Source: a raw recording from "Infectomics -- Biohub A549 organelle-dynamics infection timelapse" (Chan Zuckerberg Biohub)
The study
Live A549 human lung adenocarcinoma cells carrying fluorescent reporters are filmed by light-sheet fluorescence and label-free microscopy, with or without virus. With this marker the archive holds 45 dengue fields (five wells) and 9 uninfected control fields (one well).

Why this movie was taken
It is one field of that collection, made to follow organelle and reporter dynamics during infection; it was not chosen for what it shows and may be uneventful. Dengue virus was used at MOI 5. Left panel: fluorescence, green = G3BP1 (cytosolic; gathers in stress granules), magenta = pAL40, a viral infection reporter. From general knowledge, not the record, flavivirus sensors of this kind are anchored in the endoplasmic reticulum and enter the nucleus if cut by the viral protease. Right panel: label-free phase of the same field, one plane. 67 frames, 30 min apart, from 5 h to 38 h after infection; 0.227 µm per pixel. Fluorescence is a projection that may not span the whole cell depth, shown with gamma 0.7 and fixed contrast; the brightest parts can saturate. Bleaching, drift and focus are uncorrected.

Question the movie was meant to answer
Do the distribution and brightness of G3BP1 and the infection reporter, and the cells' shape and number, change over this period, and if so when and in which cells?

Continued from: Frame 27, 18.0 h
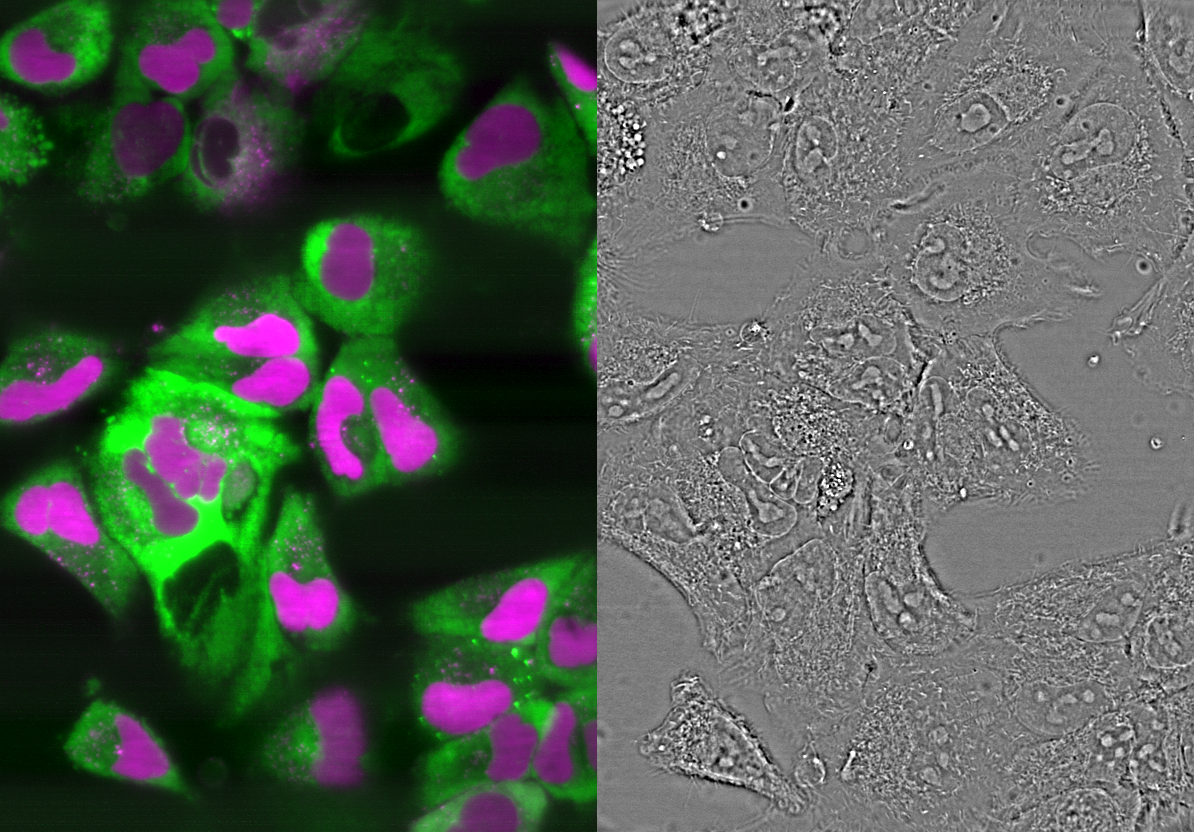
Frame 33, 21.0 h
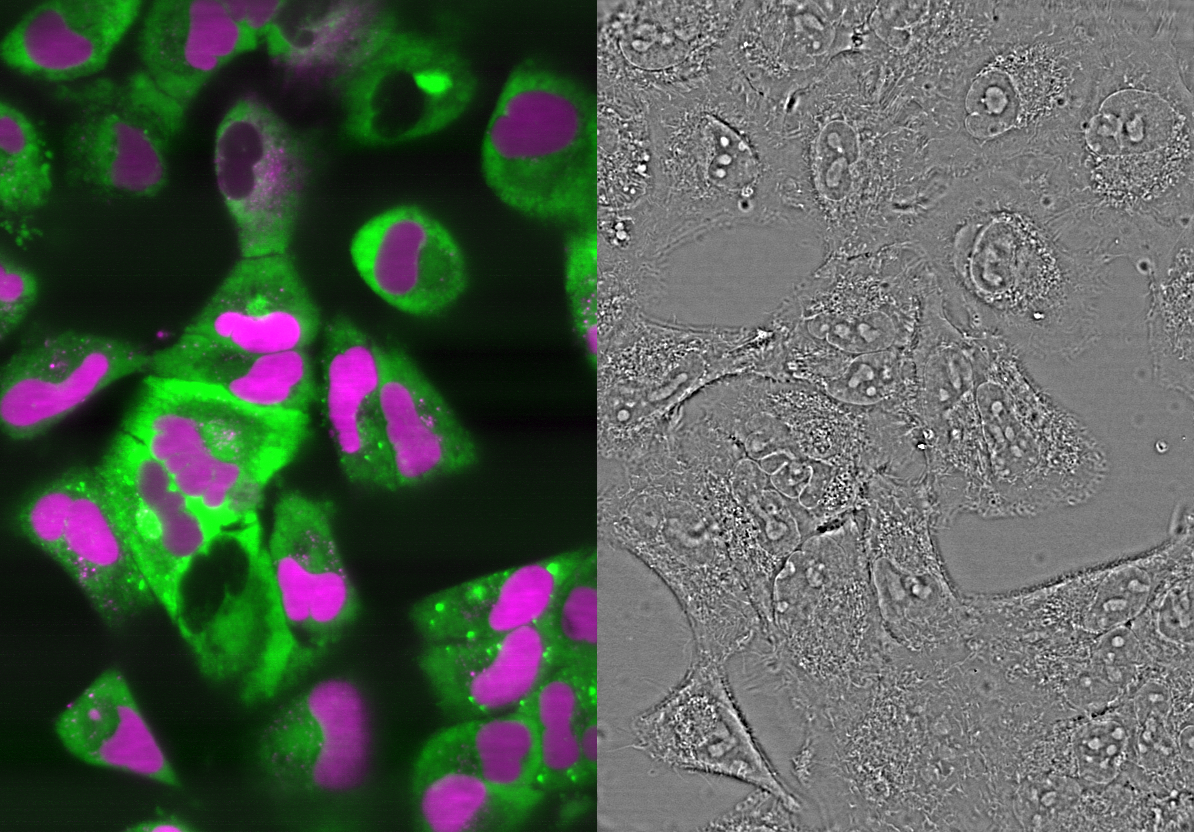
Some A549 cells now appear to mount a sustained stress-granule response. In the lower group, the sparse G3BP1 spots seen at 18 h persist, multiply by 19.5 h and lie scattered through the cytoplasm of several cells by 21 h, so surface blebs no longer explain most of them. Stalled initiation, perhaps from viral RNA activating PKR, could condense G3BP1 with mRNA, but the trigger is unproven. These cells have strongly pAL40-filled nuclei, and the cell left of the G3BP1-rich region gains similar foci by 21 h; other equally filled cells show few, so the reporter does not predict the response.

In the upper island, a pAL40-dark cell gathers G3BP1 into one juxtanuclear mass from 18.5 h. Its size and singleness suggest an aggregate or thickened cytoplasm rather than typical granules.

The lower-edge cell rounds at 18.5 h and its pAL40 is nuclear again by 19 h, favouring mitosis over rupture, although a second daughter is not clearly visible. The migrating cell pulls back from the outer pair and compacts.

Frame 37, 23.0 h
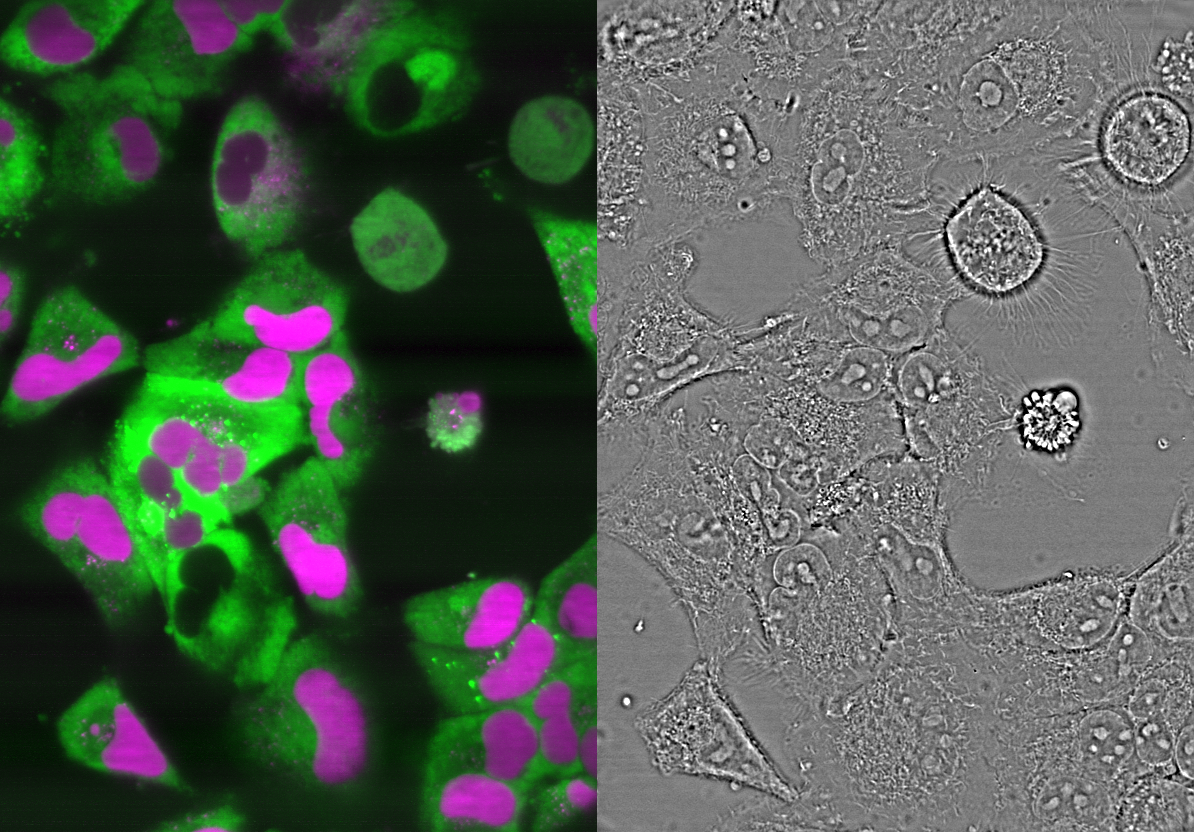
The outer cell of the bright daughter pair now dies, abruptly and probably by apoptosis. It is spread at 21 h with a strongly pAL40-filled nucleus and a few G3BP1 foci. By 21.5 h it has retracted, blebbed and broken its pAL40 into fragments, and by 22 h it is a compact, granular body with one pAL40-filled sphere. Its sister keeps an intact nucleus and stays attached, so shared ancestry and similar reporter filling did not fix their fate. Dengue could be the trigger, but one death cannot show it.

Division continues: two cells with moderate nuclear pAL40, right of the islands, round up on retraction fibres and mix their contents by 23 h; the lower has a G3BP1-excluding bar, likely a metaphase plate.

The lower group's G3BP1 foci become fewer and smaller from 22 h, suggesting partial granule disassembly, while small foci appear in the G3BP1-rich region, where nuclear lobes round up. The upper island's juxtanuclear G3BP1 mass broadens and dims, so it is not a fixed aggregate.

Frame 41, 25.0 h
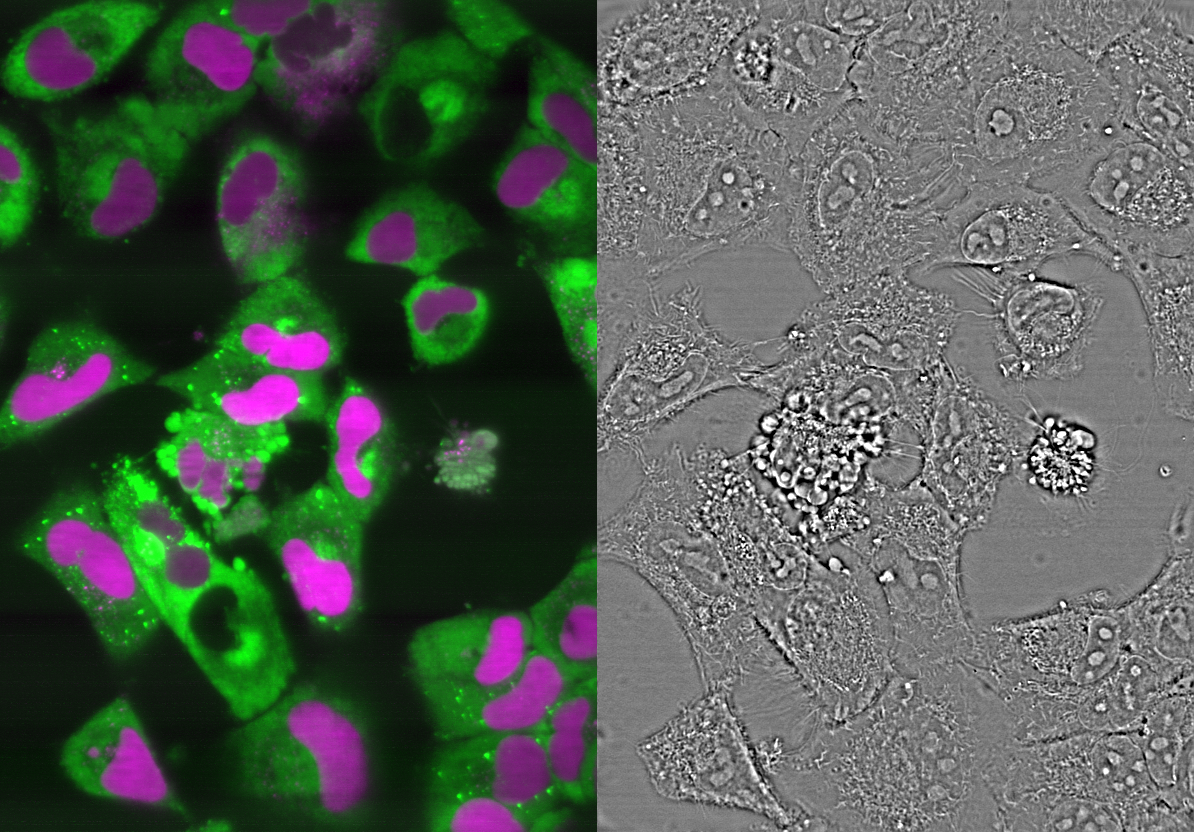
The G3BP1-rich multilobed cell now collapses, probably by apoptosis. It is still spread at 24.5 h, but by 25 h it has torn away from its neighbours, blebbed all over and shrunk its lobed nuclei. Its retraction exposes separate G3BP1-rich cytoplasm below, so that region held at least two overlapping cells. The survivor's upper end is also becoming knobbly, perhaps from early injury. Dengue may be responsible, but very high G3BP1 expression could itself be harmful.

Small G3BP1 foci appear in the bright daughters' cytoplasm by 24 h, recur in the lower group, and scatter through both left-hand cells by 25 h. These pAL40-filled cells probably form stress granules, although spots beside the dying cell may be its blebs. The whole field also shifts by about 6.5 µm at 25 h, as do other dengue wells but not the control well, so a disturbance of the plate could have helped trigger the collapse or the new foci. The dark-nucleus cell shows no clear foci, a suggestive but imperfect link.

Both mitotic cells finish dividing, the upper by 23.5 h and the lower by 24 h, and their daughters regain moderate nuclear pAL40. The earlier corpse loses its pAL40-filled sphere, suggesting that its membranes have become leaky.

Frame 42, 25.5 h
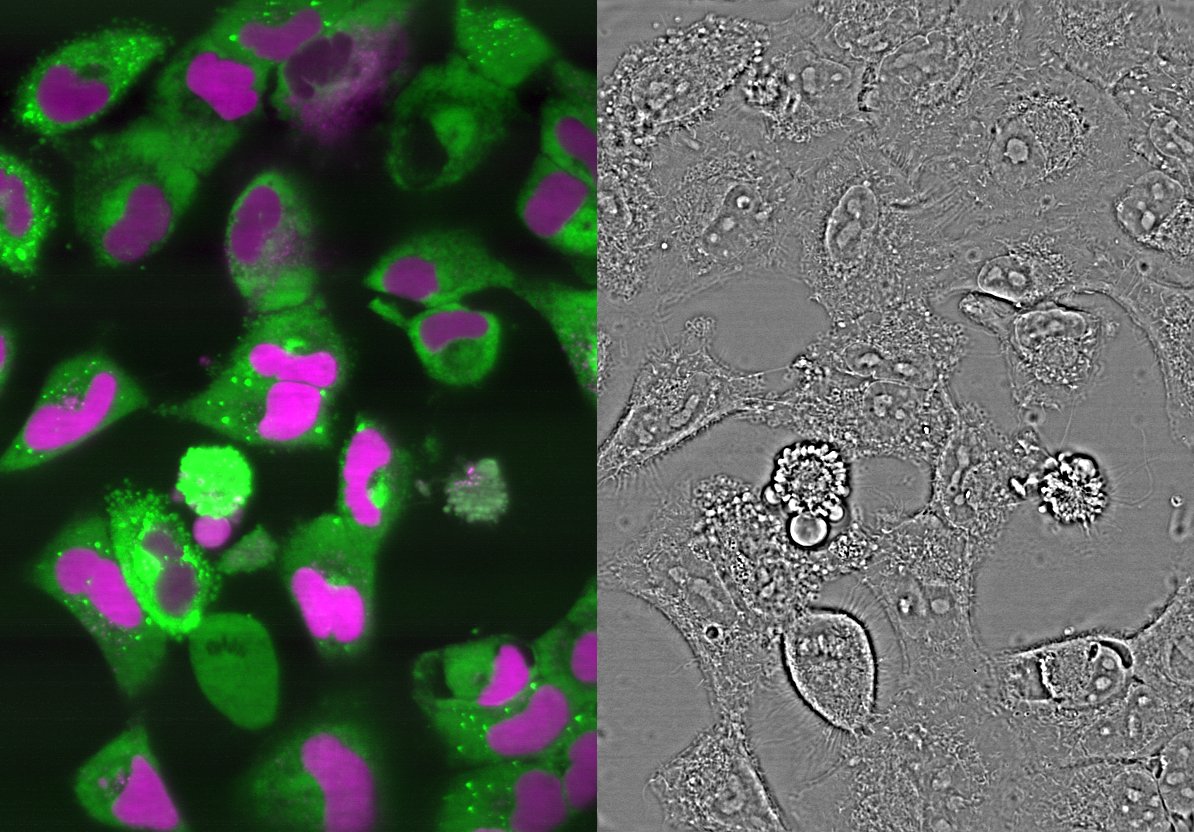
The G3BP1-rich cells now diverge: one completes its collapse, one appears to be injured and one divides. The dying cell condenses into a compact, blebbed body with a pAL40-containing sphere beside it, much like the earlier corpse, so apoptosis remains likely. The survivor, with two weakly pAL40-positive nuclear lobes, has contracted and its knobbly surface has spread around it, suggesting that it may die next.

The dark-nucleus cell rounds on retraction fibres. Its G3BP1 invades the former nuclear space around small excluded patches, probably condensed chromosomes, so it is entering mitosis. Little pAL40 appears in the mixed cytoplasm, so this cell holds little soluble reporter rather than failing to import it. The G3BP1-rich region therefore held at least three cells, not just the two I distinguished at 25 h.

In the lower group, one pAL40-filled cell abruptly opens a large G3BP1-free cavity between its rim and the cytoplasm around its crescent nucleus, a giant vacuole or local retraction. G3BP1 foci persist in its neighbours, in the left-hand cells and in the bright upper daughters, consistent with stress granules. The new spots in both upper-left cells coincide with a knobby surface and may largely be blebs.

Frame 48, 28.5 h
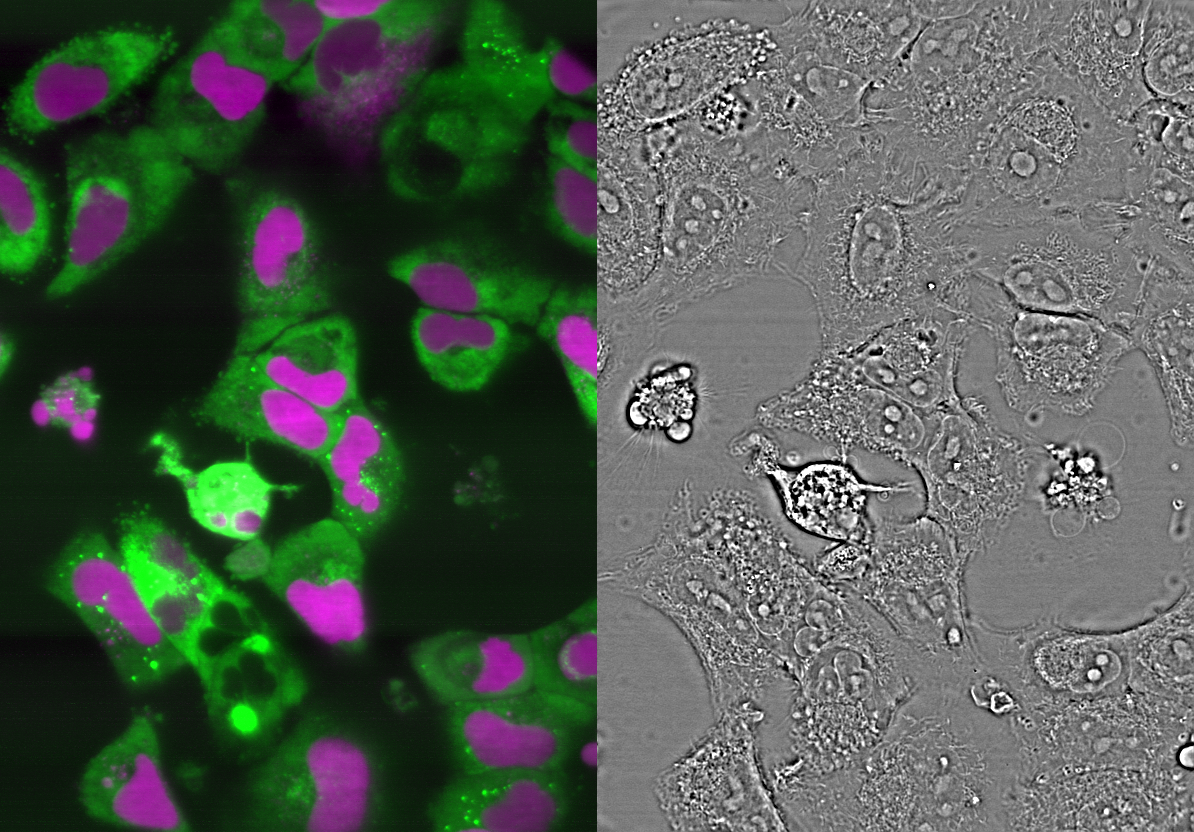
Dying cells and recovering cells now sit side by side. The pAL40-filled cell left of the central island stays spread through 28 h, then by 28.5 h collapses into a blebbed body with pAL40 packed in several spheres, probably apoptosis; few G3BP1 foci remained just before. The first corpse almost loses its G3BP1, as expected when membranes rupture late.

The G3BP1-rich survivor smooths and respreads from 26.5 h, so my prediction that it would die next was wrong. Its collapsed neighbour keeps its G3BP1 and extends processes from 27 h, making irreversible collapse less certain, though two shrunken pAL40-positive spheres still suggest damage.

The dark-nucleus cell divides by 26.5–27 h. Its daughters rebuild lobed nuclei that stay pAL40-dark, and each gathers G3BP1 into one large mass, unlike scattered stress granules.

Above the island, nuclear pAL40 rises without division as the cytoplasmic haze thins, which fits cleavage. The upper-right pAL40-dark cell fills with perinuclear vacuoles from 26 h, possibly macropinosomes, which mostly clear by 28.5 h.

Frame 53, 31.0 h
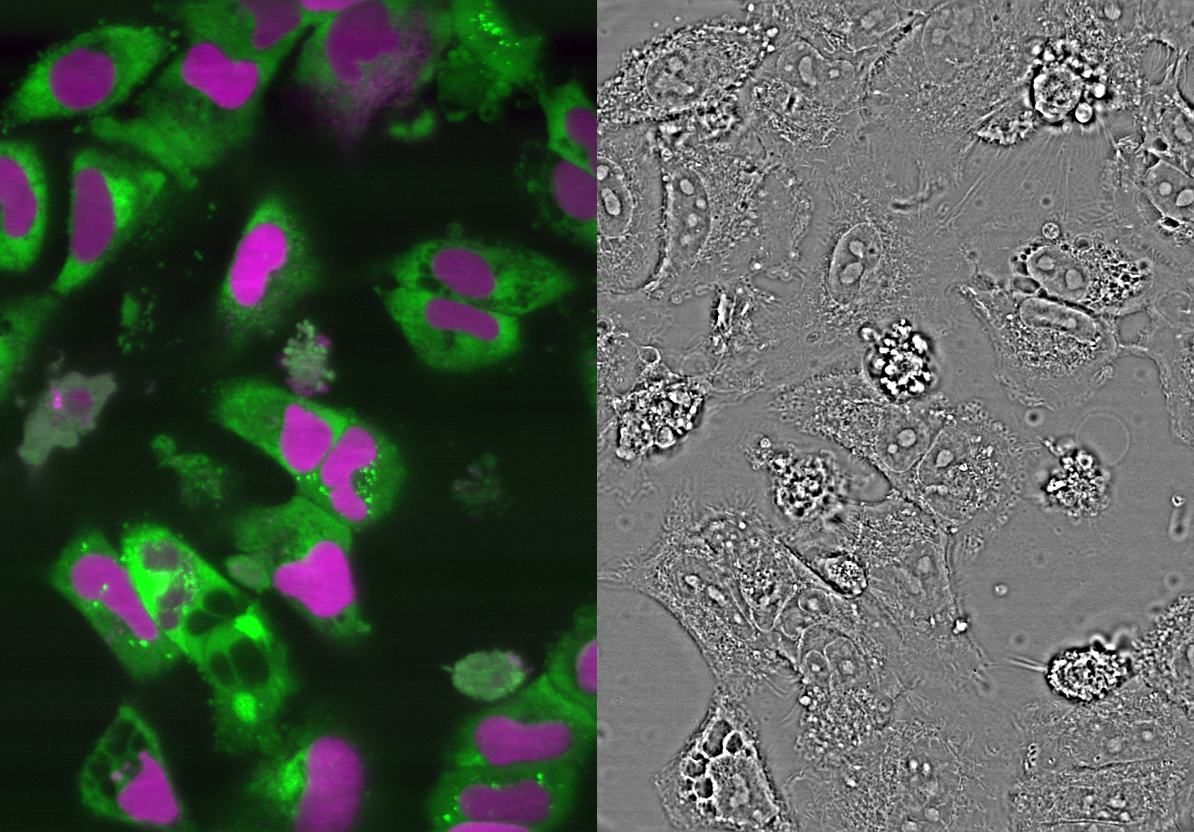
Death is now spreading through this field faster than before: three spread A549 cells collapse within an hour, probably by apoptosis. The upper cell of the central island goes from spread at 30 h to a blebbed body with pAL40 in several spheres at 30.5 h. A lower-group cell, the one that opened a giant cavity at 25.5 h and later refilled it, contracts at 30 h, blebs, then compacts with its pAL40 largely lost from view. The vacuolated upper-right cell follows by 31 h although its nucleus stayed pAL40-dark, so a filled nucleus is not required for death. Undetected infection or a bystander effect could explain that.

The collapsed G3BP1-rich cell ruptures between 29 and 29.5 h, ballooning and losing most of its G3BP1 at once, as in secondary necrosis; its processes at 28.5 h were therefore not recovery.

G3BP1 foci persist beside the curved nucleus of the island's right-hand cell, which survives its focus-poor neighbour, so probable stress granules do not mark imminent death. Large G3BP1-free vacuoles swell in the lower-left cell from 29 h while its nucleus retains pAL40. The lower pAL40-dark daughter's G3BP1 mass dips sharply at 30.5 h and is already regaining area at 31 h, so movement in depth is as likely as disassembly.

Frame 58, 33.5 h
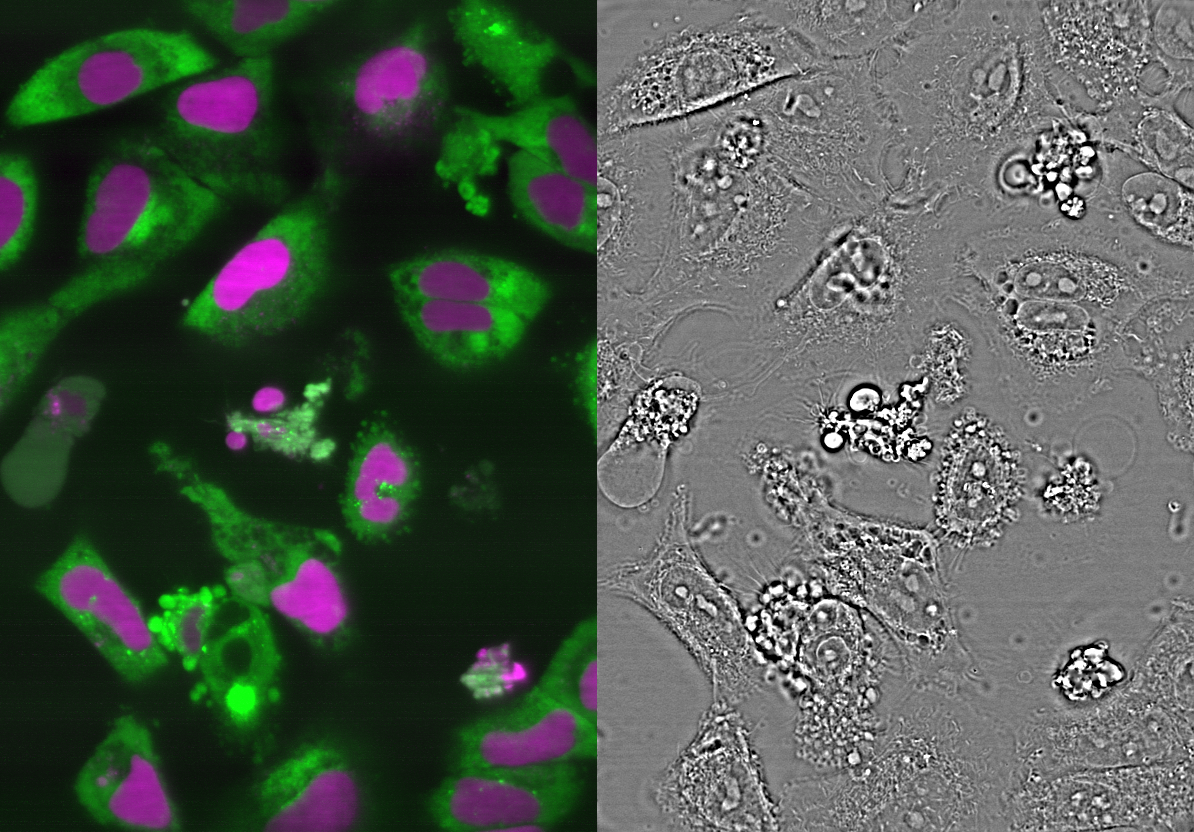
Collapse continues one cell at a time in the central and lower islands, and each step is fast. The focus-poor cell of the central pair loses its spread cytoplasm between 31.5 and 32 h, and by 32.5 h its pAL40 is packed into spheres, as in the earlier probable apoptoses. Its foci-bearing partner then retracts, detaches and grows G3BP1-containing knobs around an intact nucleus, so the probable stress granules may not have protected it for long. The G3BP1-rich survivor that respread at 26.5 h blebs and collapses between 33 and 33.5 h despite little nuclear pAL40.

Vacuolation spreads but can be reversible. The sister pair on the right fills with small G3BP1-free vacuoles from 31 h and has mostly cleared them by 33.5 h, and the lower-left cell's large vacuoles shrink while its nucleus stays pAL40-filled. Finer vacuoles now appear in the cell below the central pair. The left corpse balloons smoothly, probably as its damaged membrane lets in water.

At the top, one interphase nucleus brightens as its cytoplasmic pAL40 haze thins. This fits import, but the nucleus also shrinks and sharpens, so compaction or a change in depth may contribute. The lower-right corpse shows bright pAL40 fragments from 31.5 h, so reporter that seemed lost there was probably hidden by depth.

